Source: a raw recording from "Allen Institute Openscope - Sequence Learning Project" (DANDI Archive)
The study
Head-fixed mice on a running wheel passively watch three 2 s greyscale natural movie clips (A, B, C) while a multi-plane two-photon microscope images four visual cortical areas at two depths each. Random-order sessions come before and after training on the fixed sequence A-B-C. The study asks whether cortical neurons come to predict a learned sequence, and whether this is common to several areas.

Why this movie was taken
It is one excerpt of many, from a random-order session with no earlier training on record, 63 min in. Awake male mouse 695164 (136 days, Cux2-CreERT2;Camk2a-tTA;Ai93), anteromedial visual cortex (AM), 255 µm deep. GCaMP6f in upper-layer excitatory neurons brightens when a cell fires. Left: fluorescence. Right: dF/F against each pixel's clip median, black 0% to white +71%; flickering speckle is noise. 142 frames, about 0.42 s apart (4 raw frames averaged), 0-59.32 s; 1.21 µm per pixel; motion-corrected and smoothed. Running speed 0 throughout. Onsets (s): A 0.7, 12.8, 28.8, 32.8, 36.8, 50.8, 54.8; B 2.7, 10.8, 20.8, 22.8, 24.8, 38.8, 46.8, 58.8; C 6.8, 16.8, 34.8, 40.8, 42.8, 44.8, 52.8, 56.8; grey -1.3, 4.8, 8.8, 14.8, 18.8, 26.8, 30.8, 48.8. Not chosen for content; may be uneventful.

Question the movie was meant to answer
Which cells, if any, change brightness, when, and does this relate to particular clips or the grey screen?

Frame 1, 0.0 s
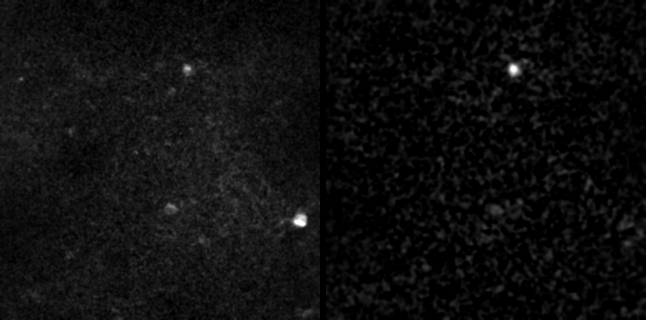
The upper-layer excitatory neurons of area AM, a higher visual area, take input from primary visual cortex and other sources, and they fire sparsely. Each spike burst opens voltage-gated calcium channels; calcium binds GCaMP6f, which brightens within tens to hundreds of milliseconds and fades over roughly a second or less, so brightness is a delayed, smoothed proxy for firing. The experiment asks whether these cells follow individual clips, the grey screen or neither, in a mouse with no sequence training on record, so learned prediction is not expected yet.

The mouse is sitting still and has been viewing grey for 1.3 s. The population is mostly quiet: dim neuropil fills the field and few somata stand out. One neuron in the upper part of the field is well above its own clip median, so it is probably firing now or has just fired. Because the recording starts mid-event, this could be a response to grey onset, a tail from an earlier clip, or spontaneous activity. The brightest soma, at the field's edge, barely departs from its median, so its brightness says little about current firing; it may express much GCaMP or hold high resting calcium. A dimmer cell in the lower centre is at most slightly raised.

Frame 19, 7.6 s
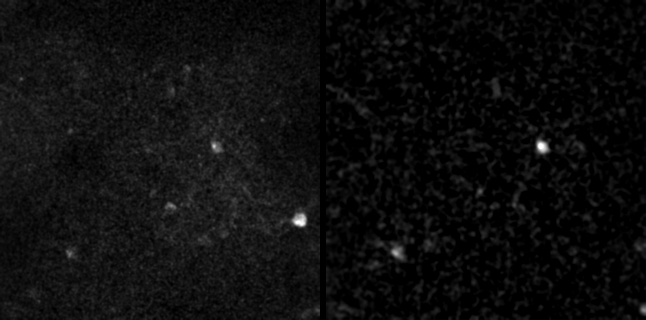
Activity passes between different single neurons rather than spreading through the population, as expected of sparse coding in upper layers. The neuron active at the start is back near baseline by 1.3 s, early in clip A, so its firing had stopped and calcium was being cleared. A far-side neuron, across the field from the bright edge cell, is then raised at 1.7-2.1 s, 1.0-1.4 s into A. At 2.5 s a different upper neuron brightens strongly and the lower-centre cell moderately; both have largely faded by 3.4 s. During B (2.9-4.6 s) an arched patch near the edge cell, probably a soma rim, rises together with a beaded process and a spot at the field's lower border. They wax and wane together while the edge soma stays near baseline, so they do not report its spiking; they may be one other neuron or a few sharing input.

The lower-centre cell is raised again at 5.0-6.3 s, during grey, so it is not exclusive to A. Another upper neuron joins it at 6.3 s; their crescent and ring shapes fit GCaMP excluded from the nucleus. By 7.2 s, 0.4 s into C, three separate cells rise in the same frame: strongly a mid-field neuron and a lower-left cell, weakly a cell in the field's corner. Shared timing after an onset is what a C response would look like, but one presentation cannot separate it from spontaneous firing.

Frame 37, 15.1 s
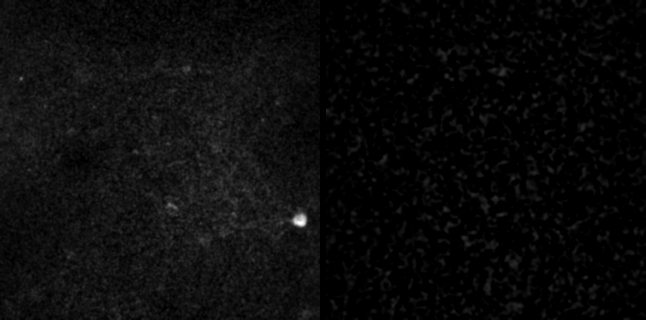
The population passes through one brief grey-screen episode and then falls nearly silent. The mid-field and lower-left neurons active during C have stopped firing and cleared most of their calcium by 8.8 s, as grey begins: the first is back at baseline and the second leaves at most a faint trace. The mid-field signal drops to about a fifth in 0.42 s, which fits a brief burst followed by normal GCaMP6f decay, so firing was not sustained.

At 9.7 s, 0.9 s into grey, two other neurons above the lower-centre cell fire clearly in the same frame, each rising by 40-45%. One clears within a frame and fires again at 10.9 s, just as B starts; the other fades slowly through 10.5 s. A response to grey or to C's offset is possible, as is spontaneous firing. The lower-centre cell is slightly raised in B at 11.4 s and perhaps 12.6 s, close to the noise. Having now risen in A, grey and possibly B, it looks unselective, or spontaneously active.

The second A brings no response in any cell through 15.1 s, just after it ends. The upper neuron and the far-side neuron that fired late in the first A stay at baseline, which weakens the idea that those events were reliable clip responses, though cortical responses often fail on single trials.

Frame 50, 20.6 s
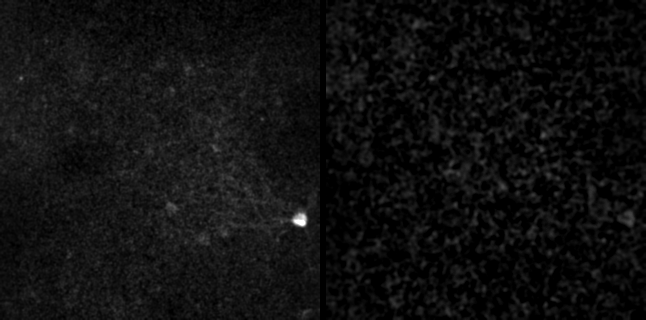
A neuron roughly 60 µm from the lower-centre cell, distinct from it and barely active until now, fires twice. It rises at 15.6 s (0.8 s into grey), peaks near 40% at 16.0 s, falls to about 13% at 16.4 s, rises again to about 36% at 16.8 s and is at baseline by 17.7 s, while the lower-centre cell itself stays quiet. The mid-field neuron that fired in C is weakly raised with it at 15.6 s. The first burst precedes C, so C cannot have caused it, and the second coincides with C onset, too early to be driven by it. Spontaneous firing or a delayed response to A's offset are both possible.

The bright edge neuron also rises modestly, to about 11% at 16.8 s and a peak near 20% at 17.2 s, still with an adjoining process at 17.7 s, before returning to baseline by 18.1 s. So it can fire despite its high resting signal. The faint start coincides with C onset, probably too early to be driven by C, although the later part could be.

The field is then silent until about 20.2 s. At 20.2-20.6 s, just before B, the edge cell rises to about 12%, and diffuse background also brightens at 20.6 s, from weak neuropil activity or a small focal shift, so this is not a B response.

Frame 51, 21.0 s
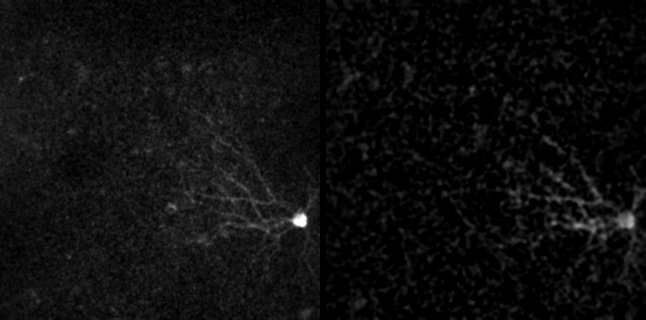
The bright edge neuron now fires, probably a burst of several spikes, and calcium rises throughout its visible dendritic tree. Its soma climbs well above median between 20.6 and 21.0 s, and branching dendrites brighten with it, on both sides of the soma. Spikes probably travel back from the soma and open voltage-gated calcium channels along these branches; thin dendrites gain calcium quickly because they have much membrane for little volume. Soma and branches rise within one 0.42 s frame, so their order cannot be resolved. Some branches were already faintly visible and the soma's dF/F rises too, so a focal shift alone is unlikely.

B began at 20.8 s. A fast visual response is possible, but the soma was already slightly raised at 20.6 s, so firing may have started before B, and that earlier rise may be this event's beginning. The rest of the population stays near baseline, so this is one cell's activity, not a shared response to B.

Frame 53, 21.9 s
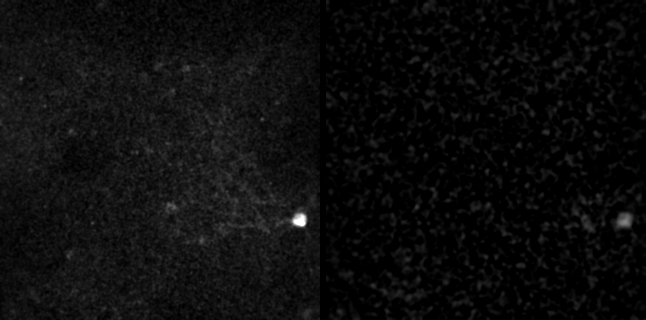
The edge neuron's burst is ending, and its dendrites clear calcium before its soma does. The soma rises further to a peak at 21.5 s, while the outer branches are already dimming and the branches nearest the soma stay bright. By 21.9 s nearly the whole tree is back near baseline, but the soma remains clearly raised. Thin branches have much membrane, and so many pumps and exchangers, for little volume, which probably lets them clear calcium sooner; the soma's larger volume fills and empties more slowly. A small change in focal depth could exaggerate the loss of the fine branches, but the outer-to-inner fading fits clearance.

Firing has therefore probably stopped or slowed about 1 s into B, while the clip is still playing. No other neuron clearly joins in. The earlier B presentations brought no comparable event in this cell, so a reliable B response looks unlikely; the back-to-back B clips at 22.8 and 24.8 s will test this.

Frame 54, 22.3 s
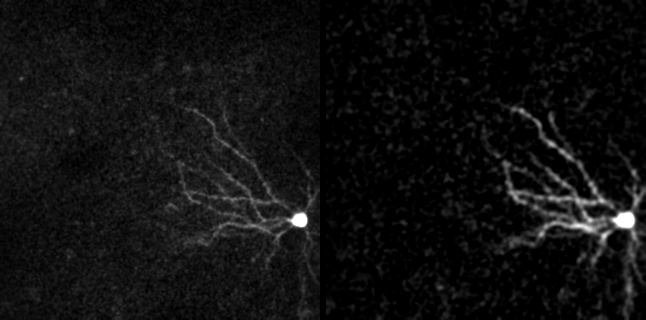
The edge neuron fires again, before its soma has cleared the calcium from the first burst. Within one 0.42 s frame the soma goes from moderately raised to the top of the dF/F scale (at least +71%), and nearly the whole visible dendritic tree brightens from close to baseline, including outer branches that had faded. This all-branch rise fits spikes propagating back into the dendrites better than local input, which would more likely light up single branches. The rest of the field is unchanged, which argues against a focal shift. The branches spread within the imaging plane, so they are probably mostly basal dendrites; an apical dendrite would run toward the surface.

The earlier suggestion that firing had ended now looks like only a pause between bursts. This burst comes about 1.5 s into B, before the next B starts at 22.8 s, so that onset cannot have caused it. It could follow late content in the clip or be spontaneous bursting. No other neuron clearly joins.

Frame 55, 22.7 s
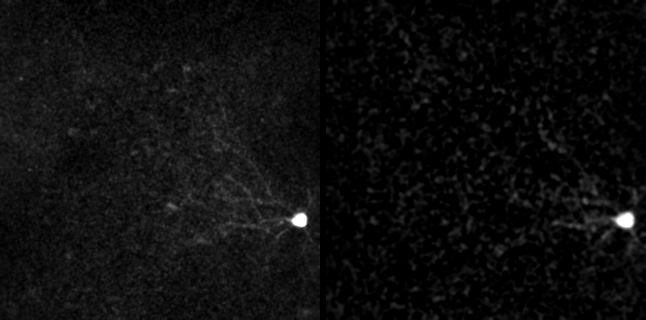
The edge neuron's second burst has probably ended or slowed, and its dendrites again lose calcium signal faster than its soma. Within one 0.42 s frame the branches fall to about a quarter of their rise, at much the same rate near the soma and far from it, while the soma stays at or near the top of the dF/F scale. Because the scale saturates there, its true change is partly hidden. The branch signal halves in roughly 0.2 s; GCaMP6f in visual cortical neurons of another mouse line halves in 0.14 ± 0.07 s after its last response peak [PMC4177405], so a drop this fast is plausible in thin, quickly clearing branches.

The same sequence followed the first burst, which supports clearance. The branches do not sink below their resting visibility and resting cells elsewhere keep nearly the same contrast, so a focal shift is unlikely to be the main cause.

No other neuron clearly fires. The next B starts at 22.8 s with this soma still loaded, so only a fresh dendritic rise would clearly mark new firing.

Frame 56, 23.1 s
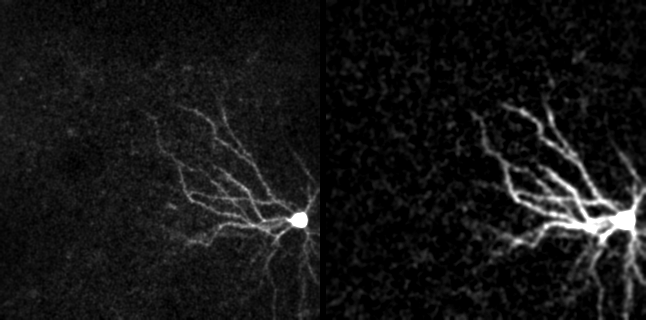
The edge neuron fires a third burst, and calcium floods almost its whole visible dendritic tree. This is the fresh dendritic rise that marks new firing despite the loaded, off-scale soma. Within one 0.42 s frame, branches on several sides of the soma go from near baseline to strongly raised, with the thick proximal stretches near or at the top of the scale and the outer tips weaker. That gradient fits spikes propagating back from the soma and weakening with distance, though local dendritic spikes could add to it. Several branches were already faintly visible along the same paths, and no other soma brightens, so a focal shift is at most a minor contributor.

The burst comes within about 0.3 s of the second B's onset, so a fast visual response is possible. But the cell had already burst mid-clip, and earlier isolated Bs drew no such event; a spontaneous bursting episode explains this equally well. A response at 24.8 s would favour B.

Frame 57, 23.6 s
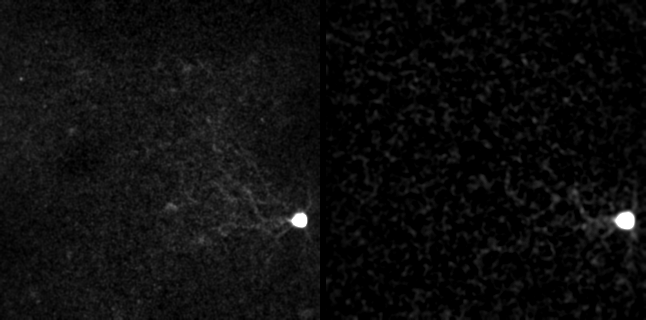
The edge neuron's third burst has probably stopped or slowed, and its dendrites again lose their calcium signal while the soma stays loaded. Within 0.42 s even the thick proximal branches, near the top of the scale before, fall to faint traces beside a still off-scale soma. The loss is equally fast from the branches nearest the soma out to those about 150 µm away, with a half-decay of about 0.13 s. That is near the fast limit for GCaMP6f, but other neurons in this field have dimmed as quickly: the mid-field soma at 8.0 s halved in about 0.2 s and one of the 9.7 s cells in about 0.1 s. Pumps and exchangers emptying thin branches therefore account for the drop.

Resting cells and puncta elsewhere hold their contrast, and the branches settle at, not below, their resting visibility, so there is little sign that they left the imaging plane. The fall and rise between 22.3 and 23.6 s are best read as two separate bursts.

No other neuron clearly joins, 0.8 s into this B. Any response here is therefore confined to one cell, and the clipped soma cannot show whether weak firing continues.

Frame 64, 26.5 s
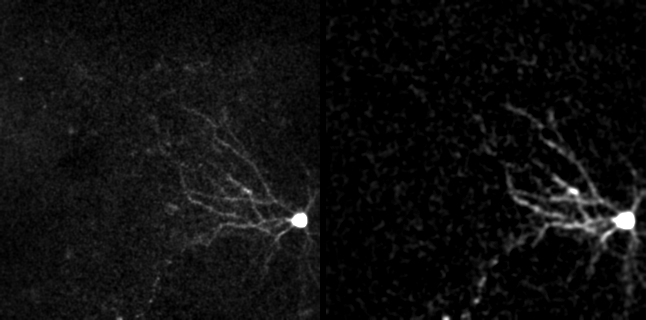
The edge neuron falls quiet for about 2 s, then fires another strong burst. Its dendrites are at baseline by 24.0 s, while the soma clears slowly, coming back within the dF/F scale and dropping to moderately raised by 25.2-25.7 s. The B onset at 24.8 s therefore brings no visible response by 25.7 s, which weakens the idea of a fast B-onset response.

From that readable level the soma rises at 26.1 s together with much of the tree, and by 26.5 s it is off scale with branches lit far from it, their signal more than doubled. This two-step growth suggests sustained or accelerating spiking. Resting cells elsewhere change by no more than their usual flicker, so the growth is calcium rather than a move in depth.

The burst starts about 1.3 s into B, near the phase of the 22.3 s burst, but nothing comparable is seen at 24.0-24.4 s. A late-B response is possible but unreliable. The arched patch, beaded process and lower-border spot that were active together during the B at 2.7 s light up again, the patch by 26.1 s and the others by 26.5 s. Because the edge soma was at baseline then, and the beads stayed dark during its strong burst at 23.1 s, they probably belong to one or more other neurons that are now active too.

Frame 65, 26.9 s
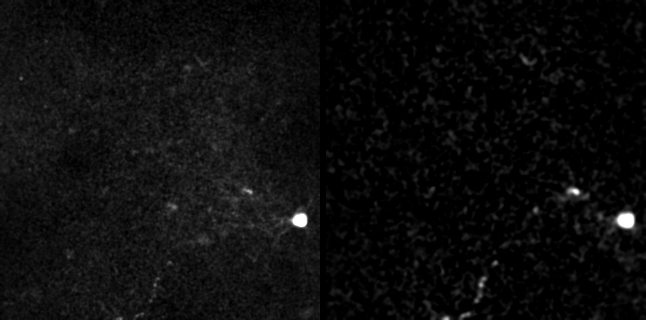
The edge neuron's dendrites empty again while its soma stays off scale, so its spiking has probably paused, though the clipped soma cannot confirm this. Nearly the whole tree fades within 0.42 s, equally near and far from the soma, with a half-decay of 0.10-0.15 s. This is as fast as after the 23.1 s burst and as fast as other neurons in this field have cleared their calcium. The branches remain slightly above their resting level and resting puncta keep their contrast, so the tree has dimmed rather than moved out of the imaging plane.

The patch, beaded process and lower-border spot stay raised while the tree fades. This supports another active neuron, or more than one; the patch could be the rim of a soma and the beads an axon or thin dendrite. Their firing overlaps the edge cell's late-B burst, so the two may share input, or coincide by chance.

Grey began only about 0.1 s ago, too recently to explain these changes. An upper structure's faint crescent is above its own usual noise for this one frame.

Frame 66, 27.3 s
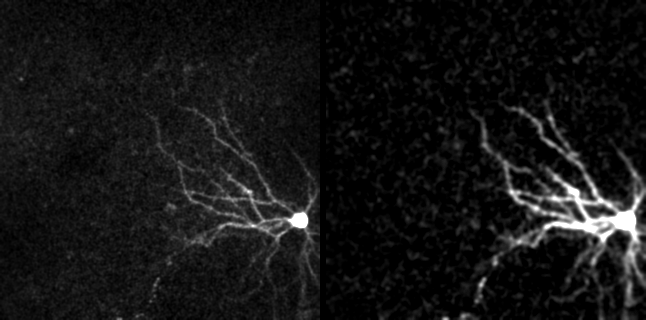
The edge neuron fires yet another burst before its soma has unloaded, and its whole visible dendritic tree shines again, with the soma and thick proximal branches off scale and the outer branches weaker. The branches go from little above rest to about twice their 26.5 s signal within one 0.42 s frame, and the area of very bright fluorescence at the soma, which had shrunk at 26.9 s, expands with them. Emptying and refilling on this timescale matches the sequence at 22.3-23.1 s, so spikes propagating back into branches that had just cleared explain it. Resting puncta elsewhere change little, which gives a depth shift only a small role.

The bright patch overlaps one of this neuron's branches and the beaded process lines up with the end of another, but both were active from 2.9 s without this cell and stayed lit while its tree was dark, so the overlap is probably coincidental.

Grey is 0.5 s old. The run of bursts began during B, so grey did not start it, though whether grey's arrival contributed to this burst cannot be told. No other soma clearly joins.

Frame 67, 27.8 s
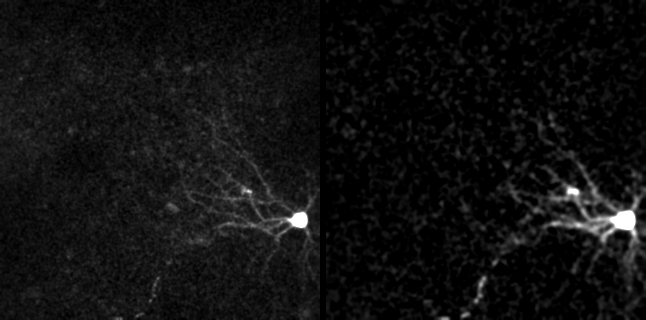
The edge neuron's dendrites are losing calcium signal while its soma stays off scale, so spiking has probably slowed, though the clipped soma cannot confirm it. Within 0.42 s the far branches fall to about a third of their rise, while the thick branches nearest the soma keep about half. This partial, outer-to-inner fading fits clearance. It is slower than after the earlier bursts, with a half-decay of about 0.3-0.4 s instead of 0.10-0.15 s, so some spikes probably continued into this interval or the burst ended only part-way through it.

The bright patch stays near the top of the scale while the branch beneath it dims, and the beaded process holds its signal while the branch leading toward it fades. Both follow their own time course, as they did at 26.9 s, which again points to a source other than this neuron.

Grey is now 1 s old, and no other soma clearly fires.

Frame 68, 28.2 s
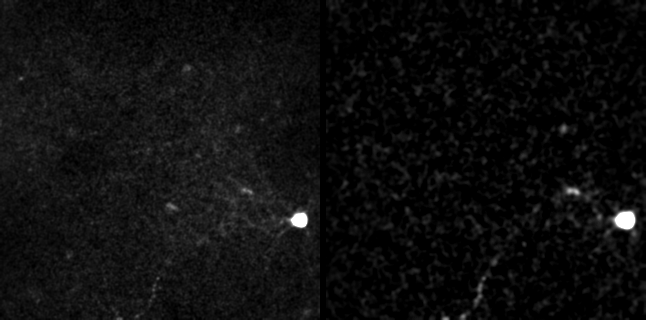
The edge neuron has probably stopped or slowed firing, and its dendrites are now almost dark, while its soma stays off scale and cannot confirm this. The fading that left the thick branches near the soma moderately raised at 27.8 s now takes those too, leaving faint stubs, and the soma loses its taper into them. With a half-decay of 0.16-0.19 s, this is ordinary GCaMP6f clearance; the branches remain at or slightly above their resting level, so there is no need to suppose they left the imaging plane. The very bright area of the soma has also begun to shrink, so it too is probably unloading beneath the clipped scale.

The bright patch and beaded process also weaken but outlast the branches. With the tree dark the patch is arched again, as it was at 3.4 and 4.6 s when the edge cell was quiet, so the arch is probably its own form, perhaps a soma rim around a nucleus without GCaMP. Its exact owner is unresolved, but it is probably not the edge cell.

A small spot above the patch is weakly raised. No soma clearly fires 1.4 s into grey. A starts at 28.8 s with the edge soma still loaded.

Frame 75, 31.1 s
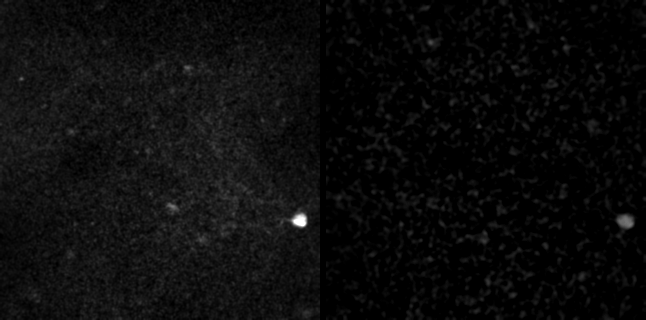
The edge neuron is finally clearing its calcium, with no sign of a new burst. Its soma stays off scale until about 30.3 s, although its very bright area shrinks from 28.2 to 29.9 s, and it is only moderately raised at 31.1 s, while its dendrites never relight. A large calcium load probably keeps GCaMP6f near-saturated for seconds, though weak firing hidden by the clipping could have prolonged this. The bright patch is nearly gone by 29.0 s and the beaded process by 29.4 s.

Meanwhile activity passes to other cells. The small spot above the patch, perhaps a soma, peaks in grey at 28.6 s. The upper neuron that was active at 0.0 s fires at 29.0 s, about 0.2 s into A, and fades by 30.3 s. The lower-centre cell is modestly raised on and off from 28.6 s, before A, to 30.7 s. At 29.9 s, 1.1 s into A, the lower-left cell rises strongly from baseline together with the corner cell. This pair also rose together early in C at 7.2 s, so the two may share input, but they are not exclusive to either clip. The far-side neuron that fired late in the first A stays quiet. Staggered timing across cells argues against a shared A response; single-cell responses remain possible.

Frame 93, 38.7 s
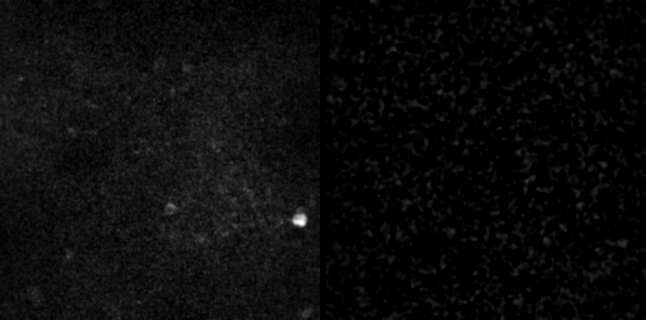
The edge neuron finishes unloading its calcium and the local population becomes nearly silent. Its soma falls from about 57% at 30.7 s to about 13% at 32.0 s, pauses at 11-18% until 33.2 s and is at baseline by about 34.1 s, with no dendritic relighting. The branches emptied more than 5 s earlier, so the soma is slow for GCaMP6f. A heavy calcium load, extra calcium buffering by abundant indicator, or sparse residual spikes, which would fit the pause, could each prolong it. The decline continues from grey into A, so neither drives it.

The upper neuron of 0.0 and 29.0 s fires repeatedly from 31.6 to 32.8 s, strongest at 32.4 s in late grey, and weakly again at 37.0 s, 0.2 s into the next A. It begins before A at 31.6 s, so A did not start that bout; learned anticipation is unlikely in random order. A small spot near the lower-centre cell flashes at 32.8 s, at A onset, and the lower-centre cell is weakly raised at 37.4 s.

At 34.1 s, 1.3 s into A, the far-side neuron fires for about one frame, at the phase of its 1.7-2.1 s event in the first A, joined weakly by a cell that also fired in grey at 9.7 s. It stays quiet late in the A clips at 12.8, 28.8 and 36.8 s, so a late-A response is possible but unreliable. The C between these A clips recruits no cell clearly.

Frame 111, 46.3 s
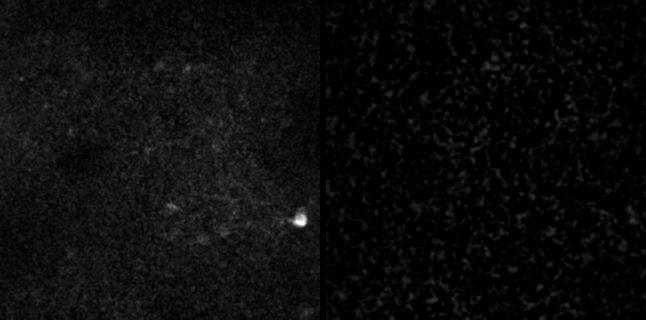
The population stays nearly silent through one B and three back-to-back C clips, with only two neurons weakly active. The lower-centre cell rises by about 16% for one frame at 40.8 s, as B gives way to C, too early for C to have driven it. An upper neuron is faintly raised at 42.5 s, 1.7 s into the first C, and a little clearer at 43.3-43.8 s, 0.5-1 s into the second, with a partial ring that fits GCaMP excluded from the nucleus. It is back to baseline by 45.0 s, so it probably fired only a few spikes, either twice or over a longer stretch. It shows no rise at 46.3 s, 1.5 s into the third C. This is the cell that fired more strongly in grey at 6.3 s, so it is not exclusive to C; weak spontaneous firing is the simpler reading. The mid-field, lower-left and corner cells that rose together early in the first C stay at baseline in all three.

The edge neuron stays at baseline at 40.0 s, 1.2 s into B, and at 41.2 s, just after B ends. Because its earlier large bursts took seconds to clear from the soma, a comparable burst in this B would probably still show. This weakens the late-B response suggested at 26.5 s and favours a spontaneous bursting episode.

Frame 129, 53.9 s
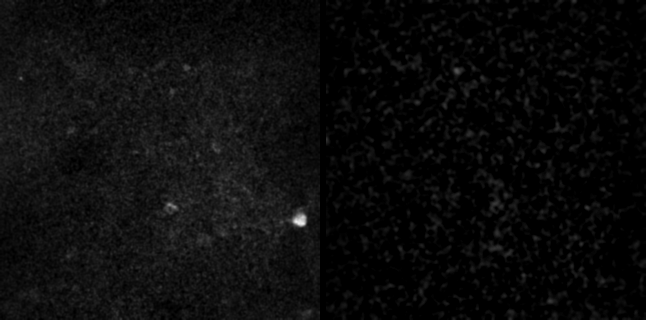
The population remains nearly silent through B, grey and A, so clip and grey-screen changes alone do not reliably recruit these AM neurons at visible levels. The lower-centre cell shows only a small, compact rise at 48.8 s, just as B gives way to grey, and is back near baseline by 50.1 s. Perhaps it fired one or a few spikes, but the signal barely clears the noise. The rise coincides with grey onset, too early for grey to have driven it; late B content or spontaneous firing is possible. In the A at 50.8 s no cell fires, including the far-side neuron that twice fired late in A.

The next C does bring one clear event: at 53.4 s, 0.6 s after onset, a neuron about 20 µm from the lower-centre cell rises by about 26% and is back to baseline one frame later. A C response is possible, but it did not rise clearly in the earlier C clips. At 53.9 s only a faint upper spot, barely above the noise, remains.

The edge neuron stays at its bright resting level, with no rise in its soma or dendrites at 47.5, 48.8 or 50.1 s. Its slow clearance after large bursts means a comparable burst in this B should have left a tail, so this further favours a spontaneous episode earlier.

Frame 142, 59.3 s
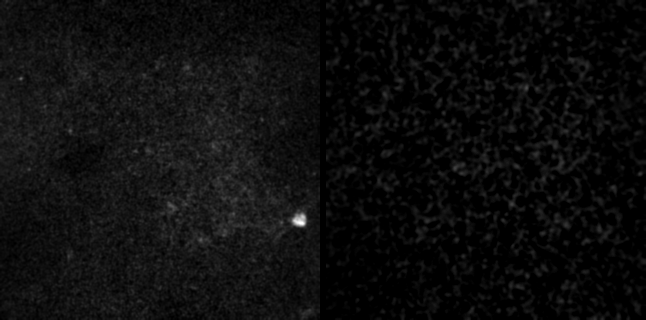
A few separate neurons fire weakly or briefly and then clear their calcium, so activity still passes from cell to cell and no clip recruits the population. Late in C (54.7 s), just before A, the lower-centre cell, the close neighbour that already fired at 53.4 s and an upper neuron near the edge rise weakly together. By 55.5 s the first two are nearly gone, and a different edge-side neuron is raised from 55.5 to 56.0 s, 0.7-1.2 s into A; all are quiet by 56.4 s. The far-side neuron shows only a trace at 56.0 s, 1.2 s into A: the phase fits its two clear A events, but the signal is close to the noise.

In the next C, a spot at the lower border near the field's corner brightens at 57.6 s. At the same phase as the mid-field neuron's strong event at 7.6 s, that neuron shows no rise. An upper neuron fires strongly at 58.5 s, late in C, but is at baseline by 59.3 s, 0.5 s into B, so this was a brief burst. Late-C responses remain possible, but different cells fire in each C. Over this minute, sparse, largely unreliable or spontaneous firing explains most of the activity better than consistent clip or grey responses; the far-side neuron is the only hint of one clip and phase recurring.

